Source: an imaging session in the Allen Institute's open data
# Two familiar pictures among six new ones: what visual cortex turns down, the mouse tends to miss

A mouse trained to report picture changes was given a set in which six pictures were new and two were already familiar. It might have been expected to do best with the two it knew. Instead it reported 95% of changes to a new picture and only 49% of changes to a familiar one. Its visual cortex showed the same imbalance: each new picture had about four times as many selective excitatory neurons as either familiar one.

A second, shorter memory worked in the same direction. A picture seen in the last half minute evoked a smaller response, and was missed more often, than one absent for a few minutes. Yet cortical activity still identified every familiar picture the mouse missed, and it kept signalling changes after the mouse abruptly stopped working. These circuits appear to tell the rest of the brain both what a picture is and how fresh it is. This animal's choices leaned heavily on freshness.

## The circuit and the experiment

Excitatory neurons in the upper layers of visual cortex combine feedforward input with local excitation and inhibition, and pass the result to other cortical areas. Four areas were imaged together: primary visual cortex (V1) and the lateromedial (LM), anterolateral (AL) and anteromedial (AM) areas. Each was sampled at about 170 and 270 µm depth, 10.7 times a second, in a four-month-old male mouse expressing the calcium indicator GCaMP6f. Leaving out 27 likely duplicates, there were 991 cells: 340 in V1, 282 in LM, 192 in AL and 177 in AM. "Activity" here means firing inferred from calcium transients, which favours bursts over single spikes.

For an hour, a natural picture flashed for 250 ms every 750 ms, with grey in between. It repeated an unpredictable number of times and then changed. Licking after a change earned water, and licking too early postponed the change. A few flashes were omitted. This was the animal's first day with the six novel pictures, so the same cells met new and old material within seconds of each other. The mouse worked for the first 37 minutes, and its success rates refer to that period. All measurements come from this one session.

## 1. Novel pictures recruit more cells

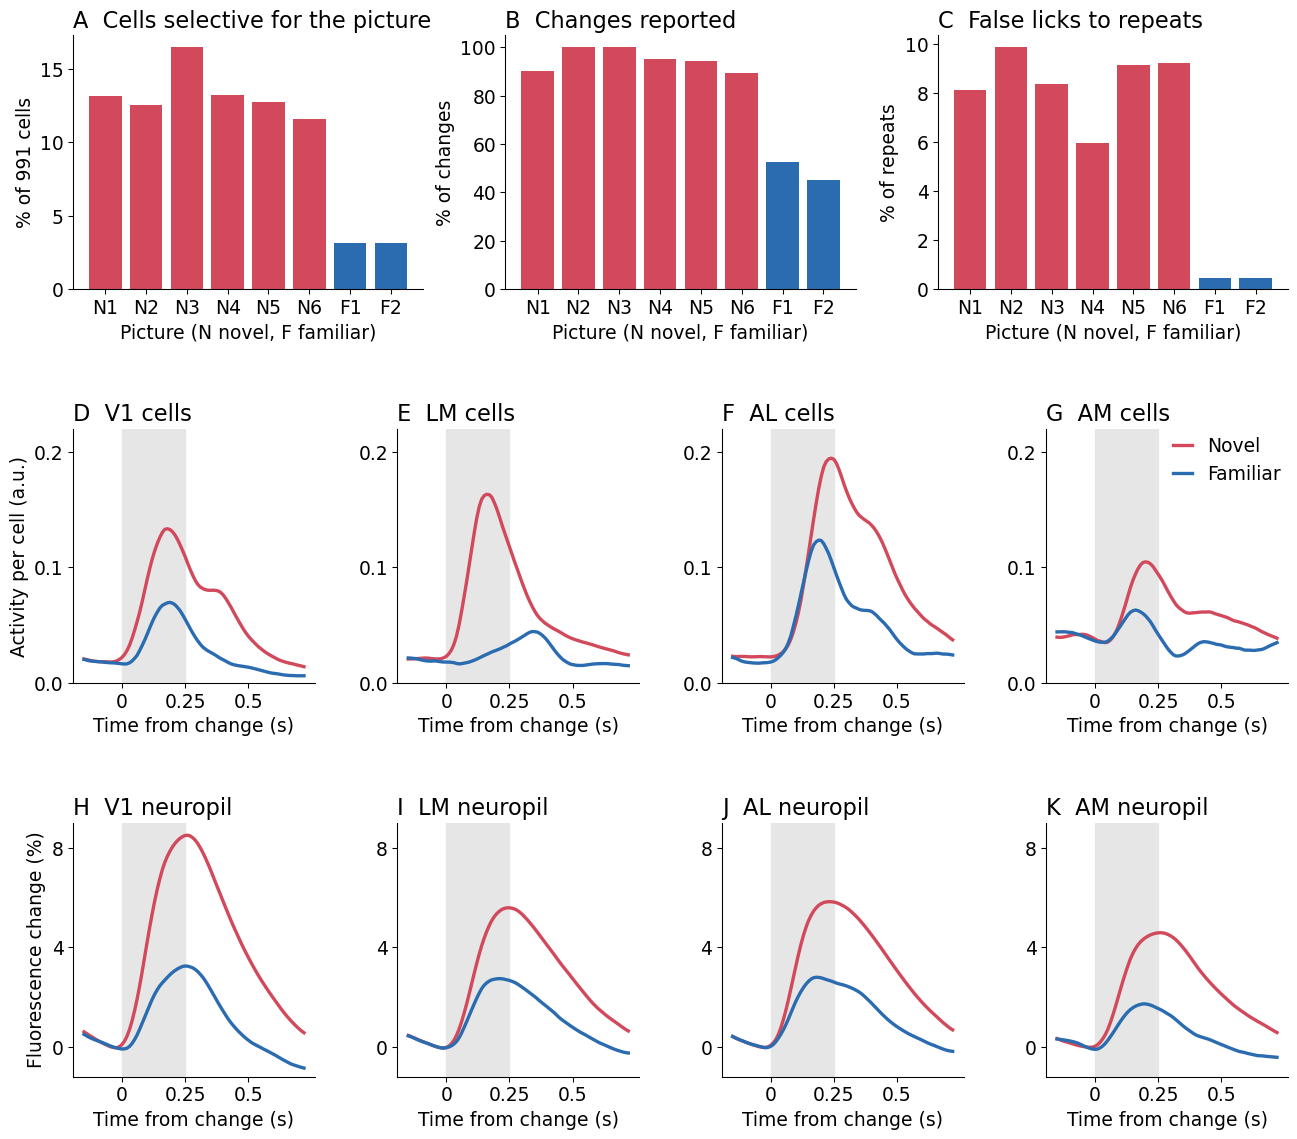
*Top: cortex and behaviour for each picture. Middle: mean activity of the cells after a change, with the flash shaded. Bottom: fluorescence of the neuropil, the mesh of axons and dendrites around them.*

Two-thirds of the cells were selective, meaning reliably more active for some picture than for the rest; chance would give 1%. Most of these, 486 of 661, were selective for only one. Each novel picture had 115 to 163 selective cells, and each familiar picture had 31. The gap was smaller but still clear when cells only had to follow a picture's flashes: 14–18% of cells for each novel picture, against 6–7%.

The code was sparse either way. The median cell produced 1.8 bouts of activity a minute, and the most active tenth of cells supplied 56% of all activity. A change activated 6.6% of cells if the picture was novel and 3.1% if it was familiar. A typical selective cell answered only 10% of its picture's flashes. The few cells selective for familiar pictures were no less dependable, at 15%. Familiar pictures thus had a smaller group of cells, whose members still responded well.

Summed activity was 2.1 times larger for novel changes and about 1.7 times larger for novel repeats. The ratio for repeats held at matched running speed and after licking had ceased. It was 1.6 in both the first and the last ten minutes, although each novel picture was flashed about 600 times. An hour of exposure did not close the gap.

Larger responses to novel pictures are known in this task, where novel pictures also drive VIP interneurons (Garrett et al., 2020, eLife). Those cells inhibit other inhibitory neurons and could bring more excitatory cells to threshold. Here the advantage came and went with the picture, so a session-long rise in arousal cannot explain it. With only two familiar pictures, however, their visual content could contribute.

## 2. The preference for novelty appears early and in all four areas

The neuropil, which pools the axons and dendrites of many neurons, favoured novel pictures from the start of its response. Between 50 and 170 ms after a change, its signal was 2.9 times larger for novel than for familiar pictures in V1, 1.7 times in LM, 1.8 in AL and 2.3 in AM. Between 200 and 450 ms, the cells' own activity was 2.2 to 2.4 times larger in all four areas.

The cells' earliest firing was more uneven, because a handful of cells and single pictures dominated it. The ratio between 50 and 170 ms was 2.2 in V1 and 6.3 in LM, where just five cells supplied 72% of the novel response. It was only 0.9 in AL and 1.2 in AM, largely because one familiar picture drove them well. Summed firing reached half its peak at about 90–100 ms in V1 and LM and 140–150 ms in AM and AL, but V1's lead shrank to 25 ms or less when weakly and strongly active cells counted equally.

During repeats, V1, LM and AM kept roughly a twofold preference. AL's summed activity was equal for the two kinds of picture, but three cells supplied 45% of its familiar response. Its other cells, and its neuropil, preferred novel pictures about twofold as well.

So early a difference suggests that familiarity is built into the pathway that first receives the picture, without waiting for a slow recognition signal. With one small patch sampled in each area, the session cannot show where it first arises.

## 3. The mouse misses pictures that its cortex identifies

The mouse reported 112 of 118 changes to novel pictures and 20 of 41 changes to familiar ones, with a median delay of 331 ms. The arriving picture mattered most. A switch from familiar to novel was caught 35 times out of 35. A switch from novel to familiar was caught 16 times out of 35.

Errors ran the other way during repeats. The mouse wrongly licked to 8.3% of repeated novel flashes and 0.6% of repeated familiar ones. Novelty made it readier to lick whether or not anything had changed. These false licks to novel pictures fell from 26% in the first five minutes to 3% in the last ten minutes of work, while the cortical preference persisted.

The cortex had not failed to register the missed pictures. The pattern of activity in the first 220 ms identified the correct picture, out of eight, on all 21 missed familiar changes, using a readout trained on other trials.

When familiar and novel sets are shown on separate days, mice achieve similar hit rates with both (Garrett et al., 2020). Mixing them may be what creates the deficit. A plausible explanation is that downstream circuits set one criterion to suit the strong novel responses, leaving familiar changes close to the borderline.

## 4. Cortex remembers for minutes which pictures it has seen

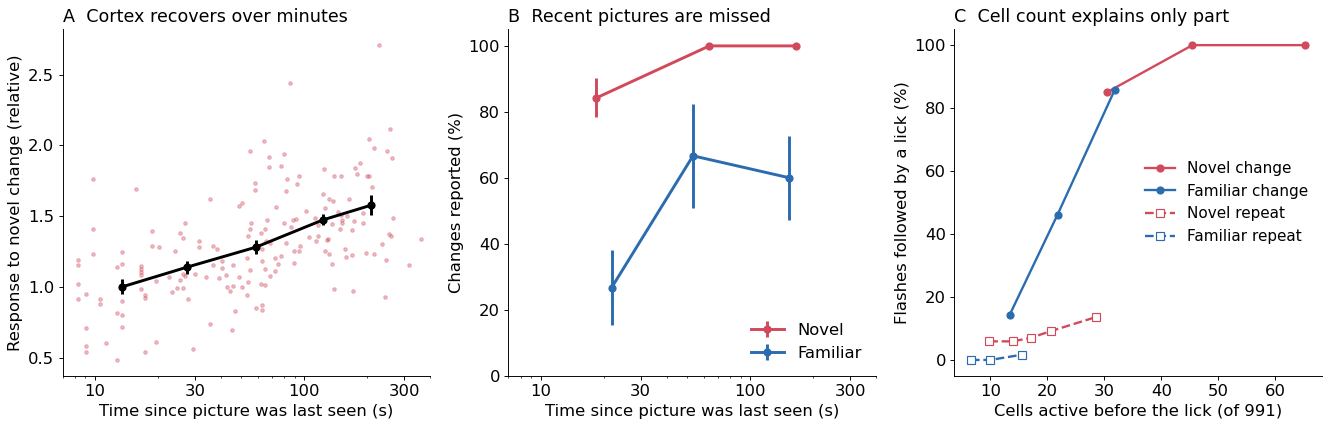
*A: single changes and their averages, adjusted for picture, time and behavioural state. B: detection against the same interval. C: licking against the number of cells active in the first 270 ms. Bars are standard errors.*

A picture returned after anything from eight seconds to several minutes, with other pictures in between. The response to a returning novel picture grew by 13% for each doubling of its absence (95% interval 10–16%; 178 changes during running). After more than 160 seconds it was about 1.6 times as large as after less than 20 seconds. Recovery was still under way beyond one minute.

This memory appeared in all four areas, at 11–16% per doubling, and for five of the six novel pictures. It persisted after the mouse stopped working, so it needed no reward. It was specific to the returning picture, because the response to the preceding flash showed no such dependence. For familiar pictures the evidence was mixed. Their initial response recovered similarly, by 15% per doubling, but their activity over the whole flash cycle did not measurably change.

Choices followed the same clock. Each doubling of absence multiplied the odds of a report by about 2.5. All six missed novel changes involved a picture seen within the previous 35 seconds, whereas all 78 returning after 40 seconds or more were caught. Familiar pictures were caught 4 times in 15 after less than 40 seconds, and 15 times in 24 after longer, a borderline difference on its own.

A published model solves this task with synapses that weaken with use and recover with a time constant of 1.5 seconds (Hu et al., 2021, PLoS Computational Biology). Such synapses would have recovered almost fully within even the shortest absence here. A much slower process must be added, perhaps slow synaptic depression or picture-specific inhibition. It may be related to the known scaling of V1 responses with how often a stimulus occurs (Tring et al., 2023, Nature Communications). Elapsed time and the number of intervening pictures could not be told apart.

## 5. Response size predicts detection, but a simple threshold fails

Familiar changes, caught half the time, show how cortical variability relates to choice. In the first 270 ms, just before the licks began, an average of 27 cells were active on hits and 18 on misses. Novel changes activated 47. For the same picture, a random hit had more active cells than a random miss 84% of the time, and the fluorescence recorded before the lick gave a similar 78%.

Much of this link was shared with other factors. The mouse began to move before its tongue reached the spout, and a small shift of the brain at 120–220 ms told hits from misses 90% of the time. Allowing for movement, pupil size, running, time and picture history reduced the cells' score to about 65%, only just above chance. For the first 220 ms alone it fell to 55%, no better than chance. The neuropil showed the difference too, so the extra activity was probably widespread, and some of it may accompany the action rather than prompt it.

A simple count of active cells does not explain the decision. When 20 to 35 cells were active, the mouse licked to 14 of 21 familiar changes but only 11% of novel repeats. Among repeats, the count did not predict false licks once picture and behavioural state were allowed for, although overall fluorescence weakly did.

Omitted flashes were another test. Only four cells were clearly excited by an omission, and the mouse licked to none of 77. When a novel picture reappeared one beat later, however, it licked 54% of the time, a pattern Hu and colleagues also describe. The cortical response was then 30–40% above that to an ordinary repeat, at about 25 active cells. This was half the response to a novel change but as much as to a familiar one, which drew licks about as often. Recovery from adaptation could thus make a repeat resemble a change. Size was again not the whole story: with 20 to 35 cells active, these flashes drew licks half the time, against the 11% for ordinary repeats.

Which cells fire probably matters as well as how many. A weighted sum of cells ranked familiar changes above novel repeats 92% of the time, against 65% for the plain sum. Even that readout recognised the missed changes as changes, so the cortex held information the decision left unused.

## 6. A late wave carries the picture into the grey interval, especially in AM

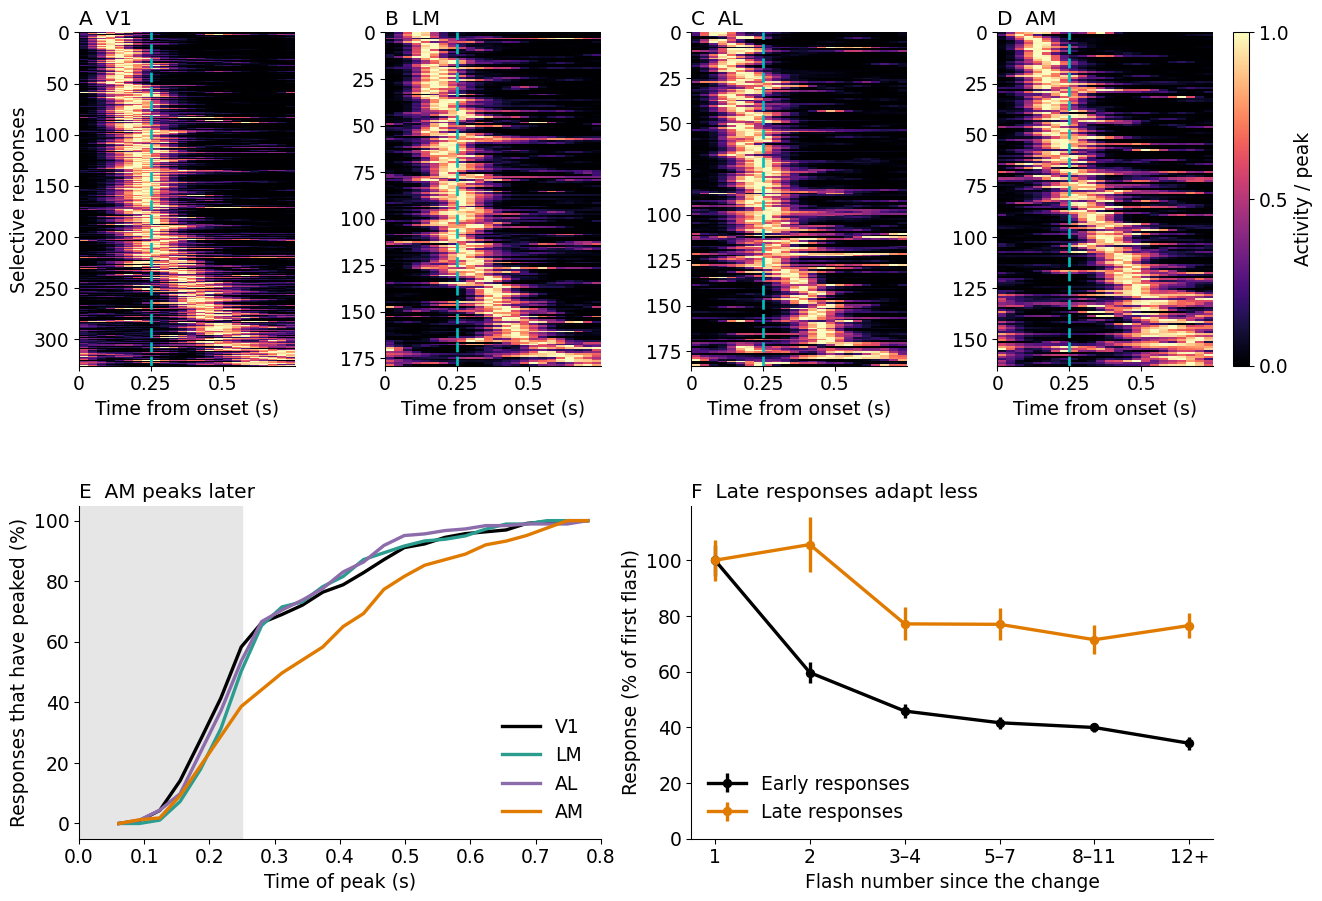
*A–D: each row is one cell's response to one picture, ordered on half the data and shown for the other half. The dashed line marks the end of the flash. E: peak times. F: adaptation during running after the mouse had quit.*

Each cell's average response to a picture had a repeatable timing, with peaks differing by a median of about 30 ms between separate halves of the data. Of 851 selective responses, 31% peaked more than 330 ms after onset, when the screen had been grey for at least 80 ms. This late share was 26–28% in V1, LM and AL, and 46% in AM. The late signals came from the cell bodies and were nearly absent from the surrounding tissue.

Lateness was only partly a property of the cell. Among cells selective for two pictures, about a quarter responded early to one and late to the other, half the share expected by chance. Many late responses may be responses to a particular picture's disappearance, or rebounds from the inhibition it evoked.

Late in the grey interval, 170 AM cells identified the preceding picture 45% of the time. Equal numbers in the other areas managed 23–33%, with chance at 12.5%. If the next flash was omitted, AM fell to about 25%, so this trace faded quickly. It fits the longer timescales reported higher in the mouse visual hierarchy (Rudelt et al., 2024, PLoS Computational Biology).

The two waves adapted differently. From the fifth flash onward, early responses fell to 41% of their first-flash size (95% interval 31–54%), while late responses kept 76% (50–110%). Late responses in V1 and AM declined little or not at all, although those in AL fell to less than half. Early firing thus emphasises that a picture has just arrived, while much of the late firing keeps reporting which picture is on show.

During the working period, responses seemed to collapse and then rebuild over successive repeats. This followed the animal's pause to drink. The third flash after a rewarded change evoked only 40% of the later response, and the dip vanished when the mouse ran on without drinking.

## 7. The mouse quits abruptly, and its cortex carries on

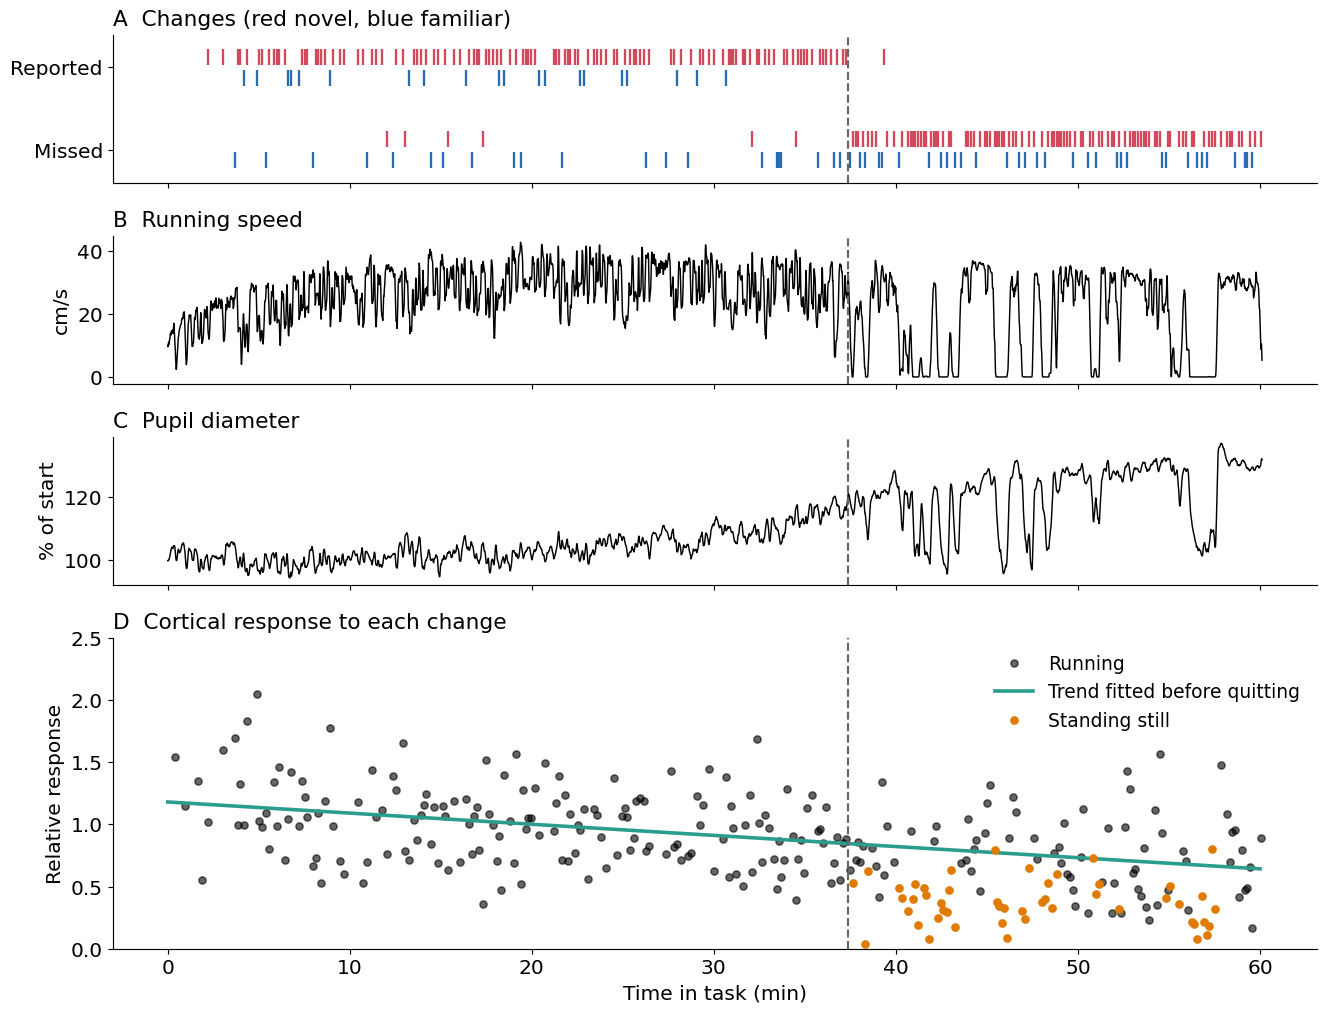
*The dashed line marks the end of sustained work. Responses are relative to each picture's mean during the working period.*

After 37 minutes and 0.95 ml of water, the mouse stopped. Familiar pictures dropped out first: in its last six minutes of work it missed all seven familiar changes while catching 25 of 27 novel ones. It then reported one of the remaining 131 changes. It did not appear drowsy: it ran for 64% of the remaining time, and its pupil during running was about 25% wider than early in the task. Satiety is the likeliest reason.

The initial cortical responses to changes had been declining steadily, by about 9% of their working average every ten minutes. Habituation, changing arousal and slow drift of the imaged tissue could all contribute. Quitting added no detectable step. The earlier trend predicted responses at 74% of the working average, and during running they were 76%, although a step of up to about 15 percentage points cannot be excluded. Activity still identified the picture on 128 of the 131 changes. Ignored novel changes during running now evoked more activity than the familiar changes that had earlier earned rewards.

Locomotion mattered much more. When the mouse stood still and its pupil narrowed, responses to changes halved, to 37% of the working average. This agrees with the known increase in cortical gain during locomotion (Heintz et al., 2022, Nature Communications).

These excitatory populations therefore weighted each picture by its history over days, minutes and the last second, and scaled the result with locomotion. While the mouse was working, that weighting went with which changes it reported, though the recording cannot show that it caused them. The decision to quit left no clear mark on the size of their responses, and may have been made elsewhere.

